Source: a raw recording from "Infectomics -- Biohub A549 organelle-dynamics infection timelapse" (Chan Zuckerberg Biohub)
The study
Live A549 human lung adenocarcinoma cells carrying fluorescent reporters were imaged in 3D over time on Mantis, a combined label-free and light-sheet microscope, in three conditions: uninfected (nothing added), dengue virus at MOI 5, and Zika virus at MOI 5. With this marker, 81 fields were filmed per condition, one well each.

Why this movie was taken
It is one field of the Zika well (B4), part of a systematic collection and not chosen for what it shows. Left: fluorescence, green = CAAX-mScarlet (plasma membrane), magenta = H2B-IFP (nucleus). Right: label-free phase of the same field, one plane. 11 frames, 120 min apart, from 5 to 25 h after infection (taking the archive's 'hours post perturbation' as the first frame); 0.260 µm per pixel. No channel reports which cells are infected. Fluorescence is a projection that may not span the cells' whole depth, reduced in size and shown at gamma 0.7 with fixed contrast; the brightest parts can saturate. Bleaching, drift and focus are uncorrected. Fields of one well can overlap, so they are not independent replicates.

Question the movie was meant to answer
What, if anything, changes in the shape, membrane, nuclei, number and arrangement of cells in a Zika-exposed culture over this period, for comparison with the uninfected and dengue wells?

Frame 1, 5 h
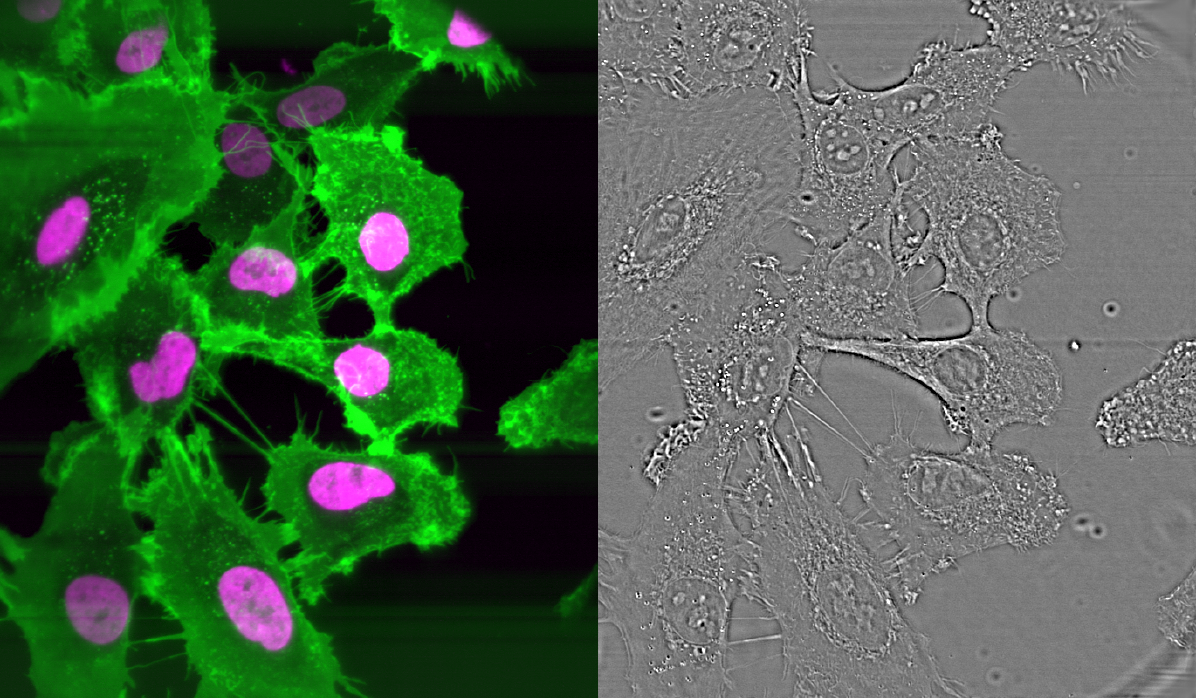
These are A549 cells, a lung adenocarcinoma line that spreads on glass as loose epithelial islands, crawls with actin-driven lamellae and divides roughly once a day. CAAX-mScarlet is lipid-anchored to the plasma membrane, so it outlines edges, protrusions and some internalised vesicles; H2B-IFP marks chromatin. Zika is known to enter by endocytosis and replicate on remodelled ER around the nucleus, with vacuolation, rounding or death usually following much later. The experiment asks whether such changes appear here. At 5 h, entry and early translation are probably under way in infected cells, but nothing here identifies them.

The cells look healthy and attached. About a dozen lie flat beside open substrate, with broad lamellae and fine spikes at the free margin. Neighbours stay joined by narrow membrane bridges and thin straight fibres across gaps, probably retraction fibres or adhesive tethers left as cells pulled apart. Membrane puncta near several nuclei are probably endosomes, and the refractile perinuclear granules in phase may be lipid droplets or lysosomes. Nuclei are in interphase, with smooth outlines and H2B-poor nucleoli; one is deeply notched, which is common in this line. No cell is rounded, blebbing or obviously vacuolated, so this is the baseline, with cell-to-cell brightness probably reflecting reporter expression.

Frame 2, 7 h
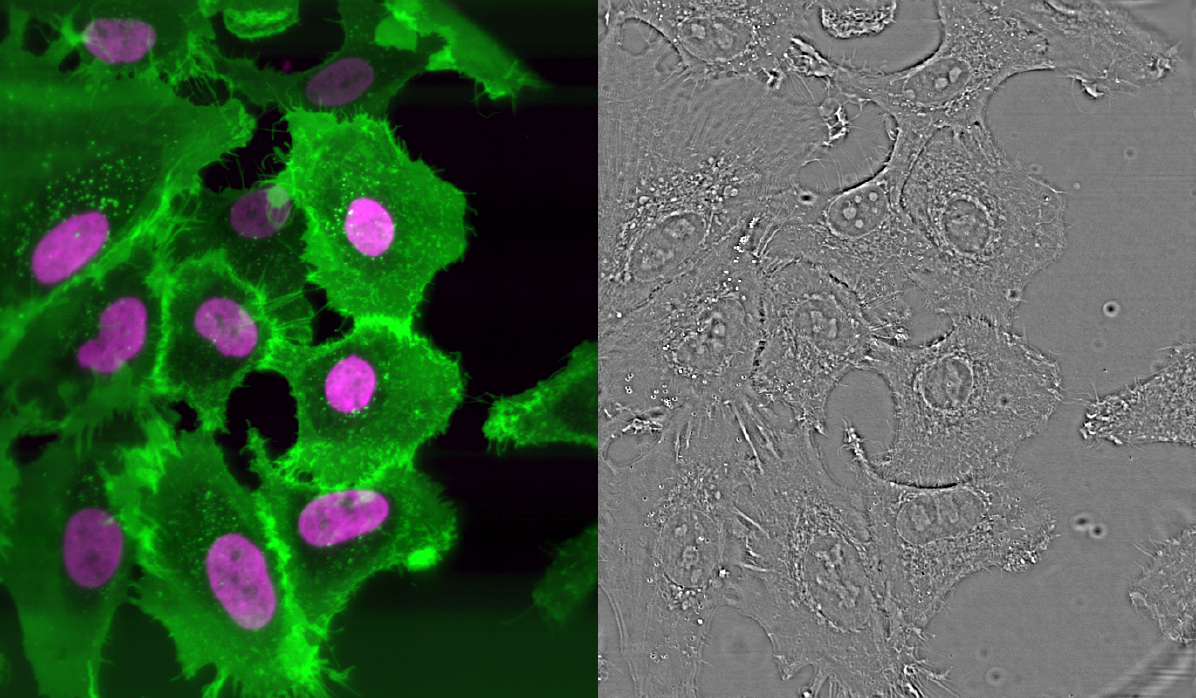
The island is knitting together: cells crawl into the gaps between them and turn narrow bridges into broad contacts. The cell that stretched a long tail toward its notched-nucleus neighbour has pulled it in or filled out around it, and now lies wide and flat with long borders against the cells on either side. CAAX is bright there, probably because apposed, ruffled membranes overlap rather than because lipid anchoring changed. The long tethers across the central gap are gone as that gap shrinks, while shorter fibres persist or form elsewhere. Movement also opens space: the dim-nucleus cell has shifted toward the island's centre, leaving clear substrate behind it.

This is probably ordinary Rac-driven spreading and cadherin adhesion, which uninfected A549 cells also show. The followed nuclei remain in interphase, without division or fragmentation. A compact, granular body at the upper edge shows no clear H2B, so it could be a rounded cell or debris; it is not evidence of Zika damage.

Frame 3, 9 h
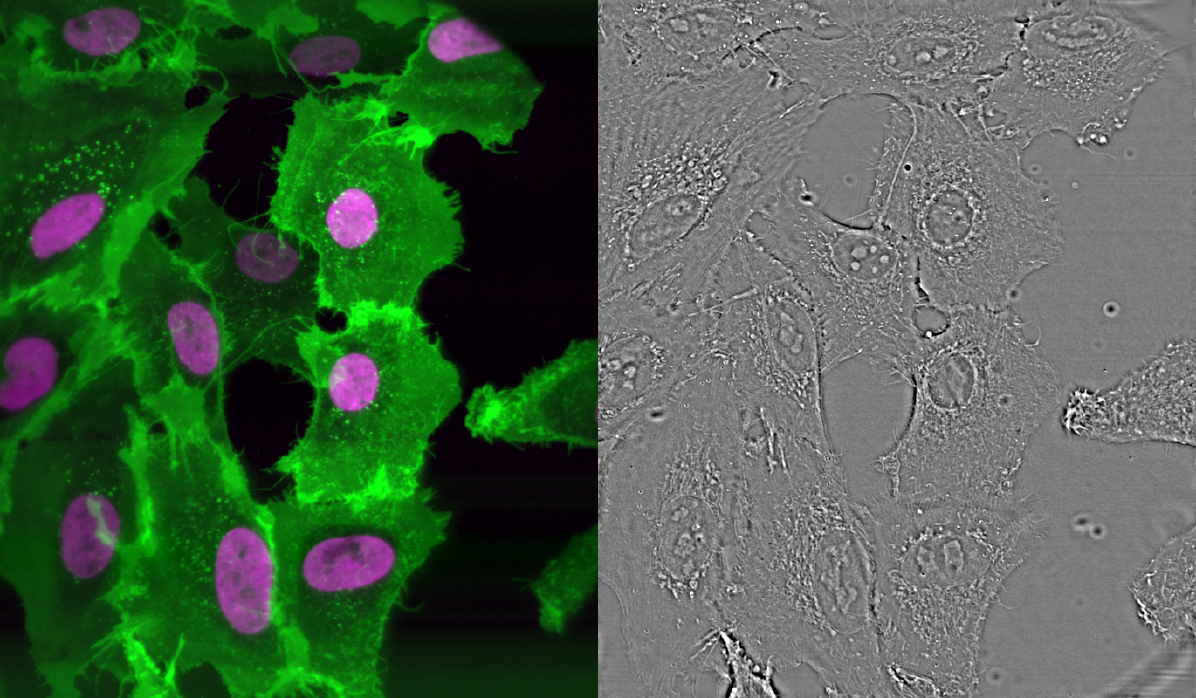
The island is trading contacts rather than steadily sealing: some cells pull apart as others meet. The central cell loses its broad bridge to the lower-right cell, and the gap between them enlarges with only thin membrane strands nearby. Its nucleus becomes longer and less indented, probably because the cell body narrows and traction reorients it. The dim-nucleus cell moves deeper between its neighbours, filling space there while opening substrate behind it. Curved CAAX strands crossing its nucleus are probably tethers or retraction fibres left on its surface as the overlapping neighbour withdrew.

At the upper right, the cell that was already at that margin at 5 h has swung back toward the island. Its nucleus, out of view at 7 h while its lamella stayed, has returned, and it now meets the upper right-hand cell along a CAAX-bright edge. The bright contact between the two right-hand cells persists, so adhesion is not failing generally. The notched-nucleus cell has shifted outward.

Visible nuclei remain in interphase, without fragmentation. This is probably normal contact turnover during migration; no obvious rounding or vacuolation points to Zika damage.

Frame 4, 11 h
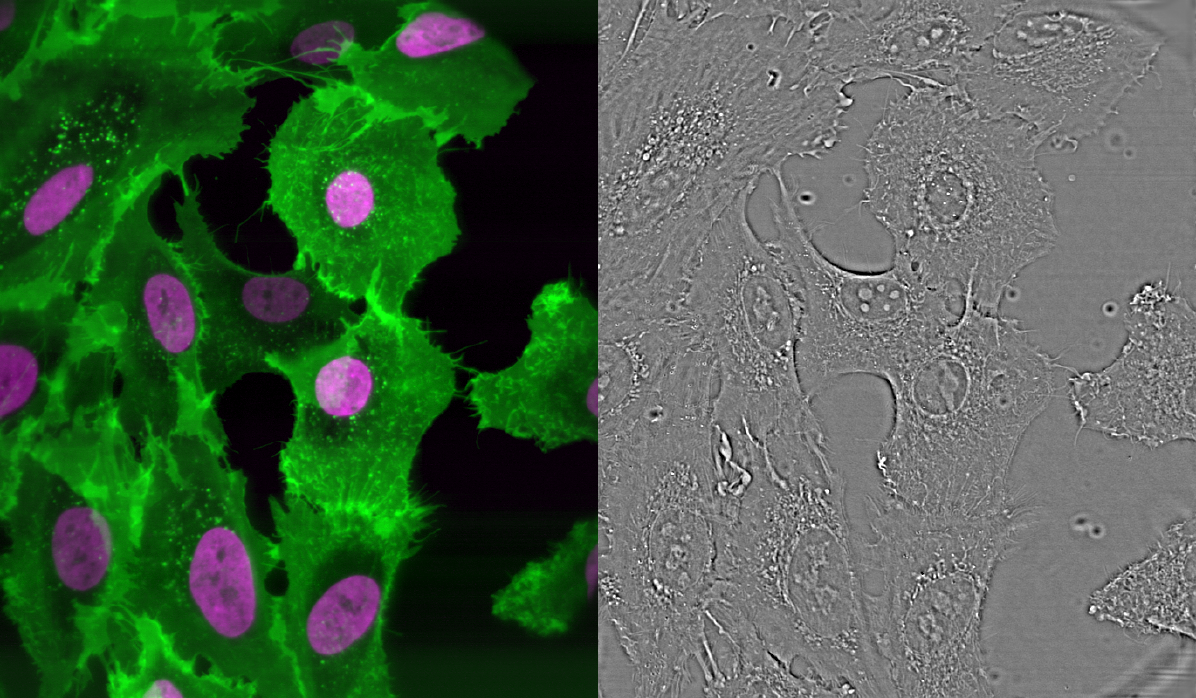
The island keeps exchanging contacts, now with clear signs of tension. The two right-hand cells, which met along a broad border at 9 h, now hold on through a narrow, CAAX-bright neck. The lower of them has instead joined the dim-nucleus cell, closing most of the small hole between them. The dim-nucleus cell's free edge is now a smooth concave arc, probably a contractile actomyosin cable strung between adhesions; a tall arm of the same cell rises at its left end, separating the main opening from a smaller one. The strands that crossed its nucleus have gone, which fits transient tethers on its surface.

Further down, the lowest right-hand cell has turned its nucleus obliquely and partly parted from its left neighbour, leaving small gaps. The separate cell across the open substrate has shifted its ruffles from the tip facing the island to its upper side, while fine filopodia nearly bridge the remaining gap.

Nuclei in view remain intact and in interphase. Motile remodelling explains this without invoking Zika, whose early effects could still be invisible here.

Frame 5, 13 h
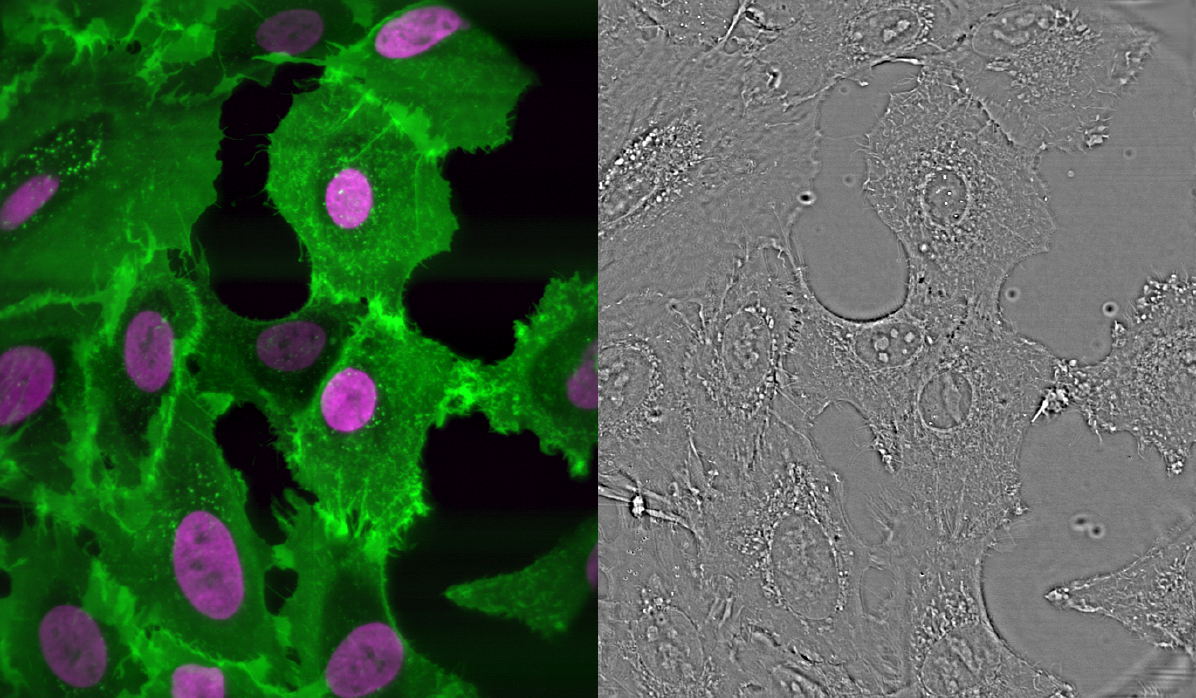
The island gains a new contact while its upper gap changes shape. The separate right-hand cell, which was only probing with filopodia at 11 h, has reached the island and joined its neighbour through a CAAX-bright, ruffled bridge. That bridge is also refractile in phase, so its brightness probably reflects stacked membrane folds; protrusion likely made the contact, but junctional proteins are not shown.

The upper-left cell has spread over the small opening beside the dim-nucleus cell's tall arm, so the arm no longer stands free and a single elongated gap remains. The dim-nucleus cell's smooth arc has moved down with its nucleus and deepened around the rounded lower end of that gap, which supports tension in that edge, though myosin remains unseen. Meanwhile the narrow neck between the two right-hand cells has broadened again, so that adhesion was remodelled rather than lost. The lower separate cell has drawn its near end into a tapered point aimed at the island, suggesting polarisation.

Nuclei in view remain intact and in interphase, with no obvious vacuolation or rounding. The culture still shows motile turnover rather than recognisable Zika damage.

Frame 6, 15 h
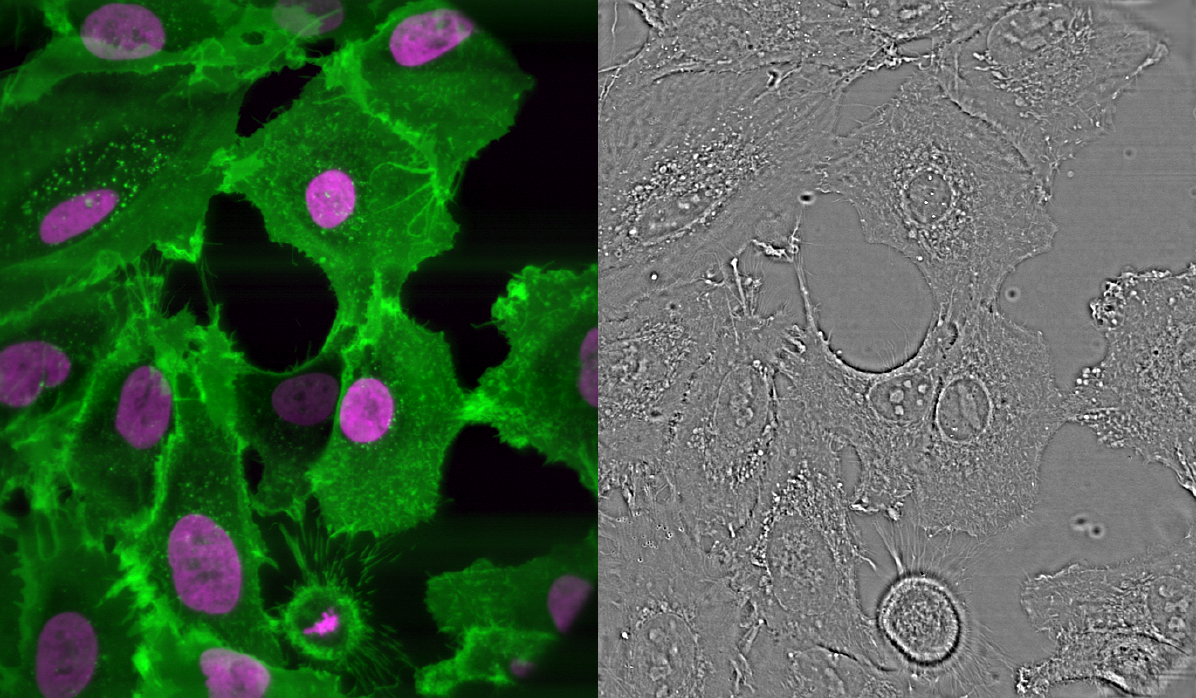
The lowest right-hand cell has entered mitosis, the first seen here. At 13 h it lay flat with an interphase nucleus; now a sphere stands in its place with H2B condensed into an irregular bar, probably prometaphase or metaphase. Rounding is known to come from cortical actomyosin tension, osmotic pressure and loosened focal adhesions, and gives the spindle room. The radiating CAAX fibres are probably retraction fibres still anchored to the substrate. Its smooth phase outline, without blebs or scattered chromatin balls, argues against apoptosis or Zika-induced rounding, though its infection status is unknown.

Elsewhere, the upper right-hand cell has spread across to the upper-left cell, splitting the elongated gap in two. Left of the arc a new fibre-crossed hole has opened, separated from the arc-edged gap only by a taut strand, probably the remains of the dim-nucleus cell's arm. The dim-nucleus cell and its neighbours have nearly closed the lower hole. The right-hand bridge survives but has thinned and lost its refractile folds. The lower separate cell has lost its taper and become broad and ruffled. A small H2B body near its lower margin could be a micronucleus, a nuclear fragment or part of another cell.

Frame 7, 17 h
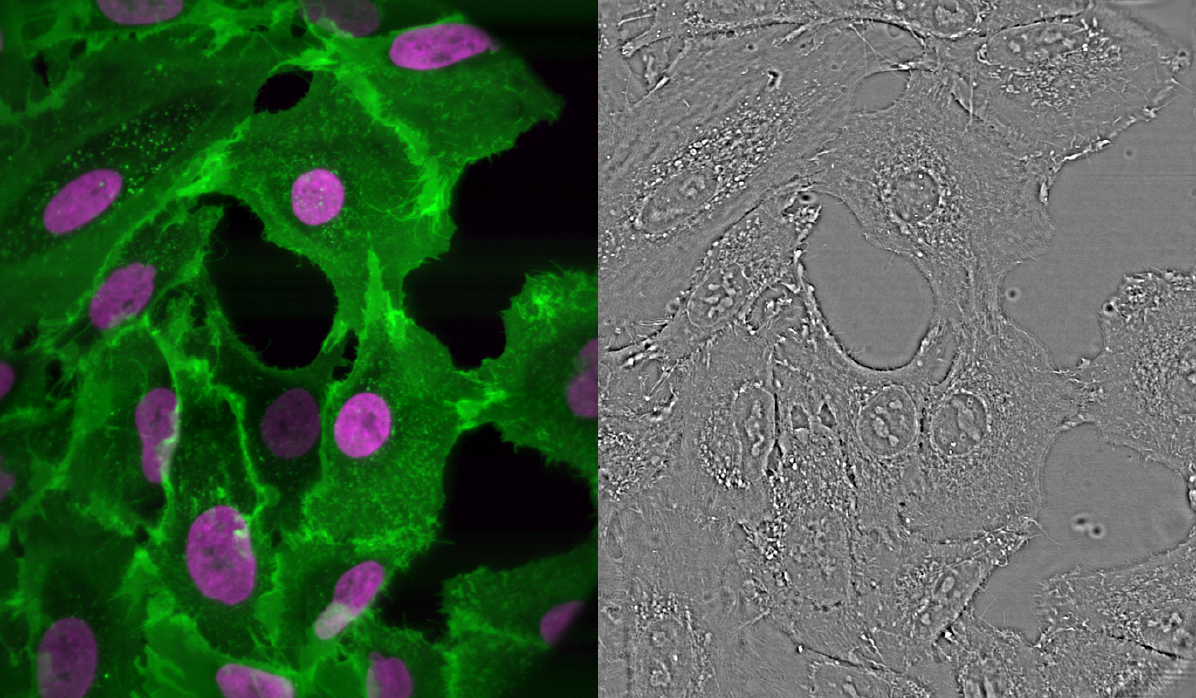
The rounded cell has very probably completed mitosis and re-spread. The sphere and its condensed H2B bar are gone; two interphase-like nuclei, absent nearby before, now lie there in flat cells, one cut by the field's edge. Anaphase and cytokinesis fell between frames, so the pairing is inferred, and it is insecure: the cut nucleus is about a third dimmer in H2B and could belong to a cell that moved in from below. It carries a small round H2B bud, either a micronucleus or a nuclear bleb. Decondensed chromatin and adhesive, textured cytoplasm strengthen the case against apoptosis. CAAX crossing the other nucleus's end probably marks an overlapping membrane fold.

The re-spread cell borders the island, helping fill the space below it, while the small hole beside the dim-nucleus cell has all but closed. To the left, a cell, probably the notched-nucleus one, has moved up between its neighbours, sealing small openings but not the large arc-edged gap.

The central cell's nucleus, a smooth oval until 15 h, is now narrowed and indented along a CAAX-bright border. Neighbour pressure would explain this, but in other cells Zika's perinuclear viroplasm also presses nuclei into a bean shape (PMC8699624), and nothing here separates the two. The right-hand bridge holds; infection remains unmeasured.

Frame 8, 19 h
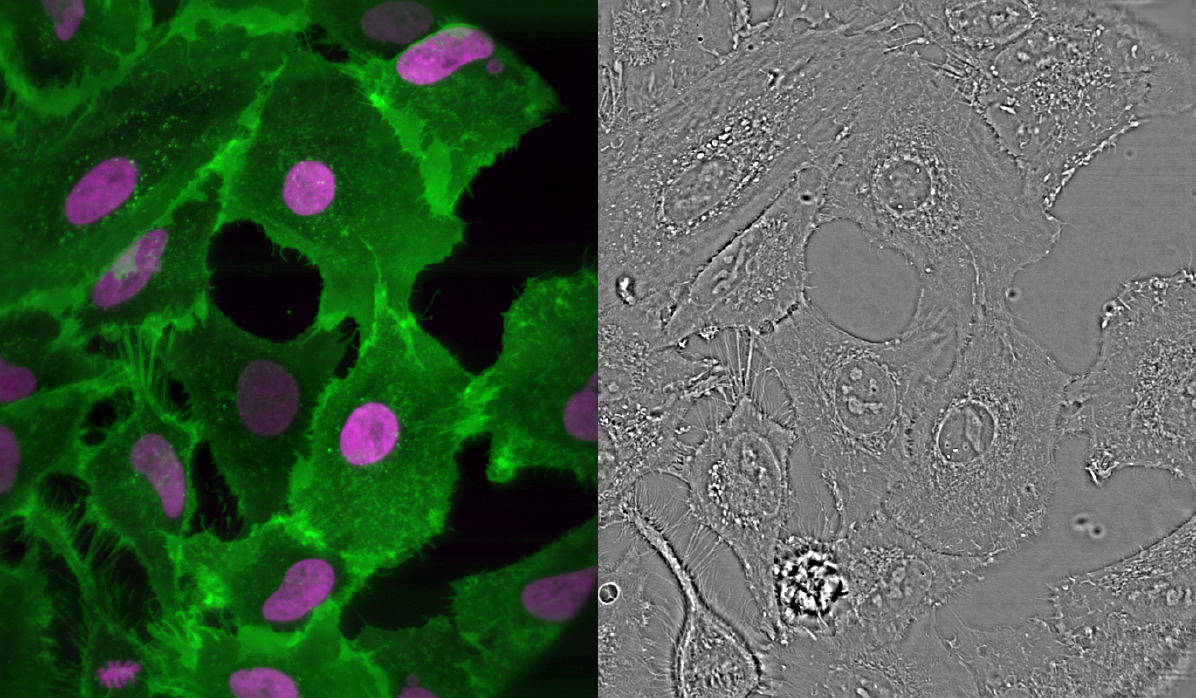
The island loosens on its lower left as one cell enters mitosis and another probably dies. Near the lower margin, a cell has compacted its H2B into a ragged bar, probably prometaphase or metaphase, while drawing into a smooth flask with many lateral retraction fibres. Its long tail runs back over the ground of the flat, dim lower-left cell seen at 17 h, which it very probably is.

The largest nucleus in the field, in the cell beside it, has vanished. Exactly at its former position sits a dark, bubbly phase body with patchy CAAX and no detectable H2B. A dying cell that blebbed and lifted beyond the fluorescence projection fits best, though chance debris cannot be excluded. This is the first plausible death; one case cannot be assigned to Zika.

The dim-nucleus cell has lost its left-hand contacts, opening gaps crossed by taut fibres. The large-nucleus cell's body lay in just that place at 17 h, so its collapse, with the mitotic cell's rounding, probably explains the loosening. The right-hand bridge has widened again, so detachment is local. The central cell's nucleus is now clearly concave on one side. A small H2B body beside the upper-right nucleus may be a micronucleus; no division of that cell has been seen.

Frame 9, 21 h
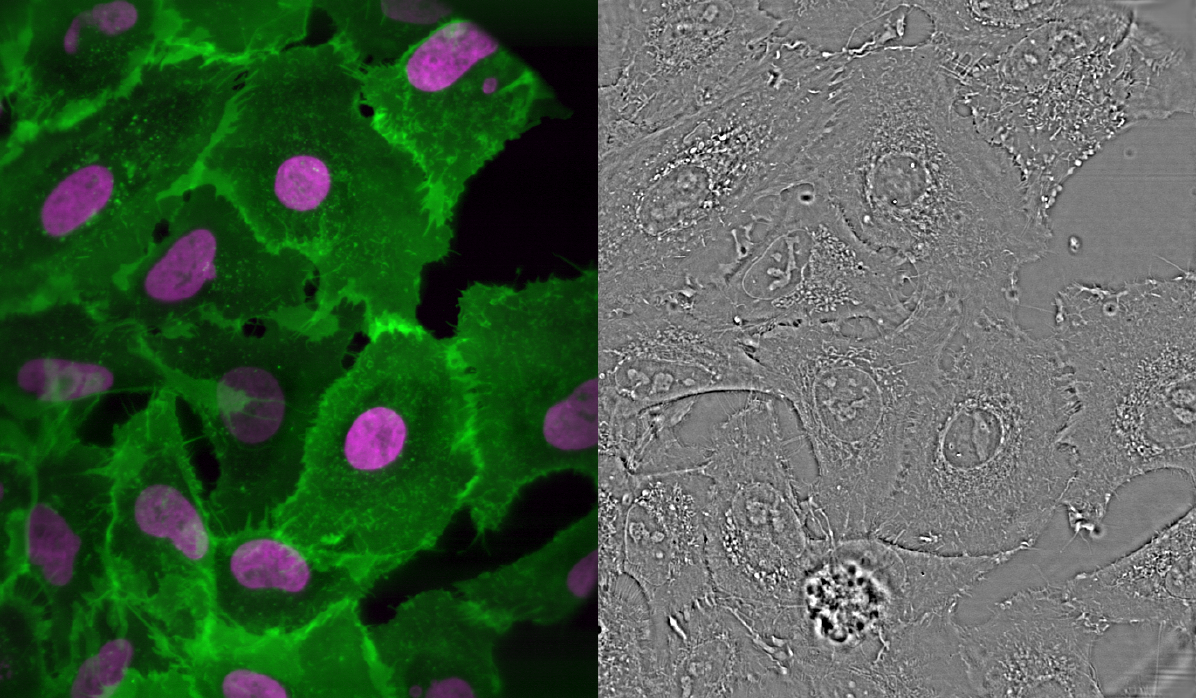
The island re-knits, this time by closing the long-lived arc-edged gap. The cell on its left flank has spread into the space, its nucleus moving inward and becoming broader, which fits a cell body that has flattened out; a small lobe remains on the nucleus. Its sheet now meets the upper and dim-nucleus cells, leaving only pinholes. The right-hand bridge has become a long, ruffled border.

The dim-nucleus cell regains contact on its left, where a cell newly in from the left edge lies close by and a membrane tongue and fine fibres overlap its nucleus, though gaps persist below. The neighbouring central cell keeps its concave nucleus.

Near the lower margin, the condensed bar and tailed flask are gone and flat cells with interphase nuclei lie there, so mitosis probably finished. Two of these nuclei have about the H2B level of the dim lower-left cell, so they are its likely daughters; no nucleus accounts for the bright, large one lost by 19 h, which strengthens the case that its cell died. The bubbly body persists without H2B and shifts opposite to the nearby nucleus, suggesting a corpse loosely resting on living cells. The upper-right cell's small H2B body persists, now clearly apart from its nucleus, favouring a micronucleus.

Spreading and proliferation still dominate. Infection is unmeasured, and the concave nuclei are not specific to Zika.

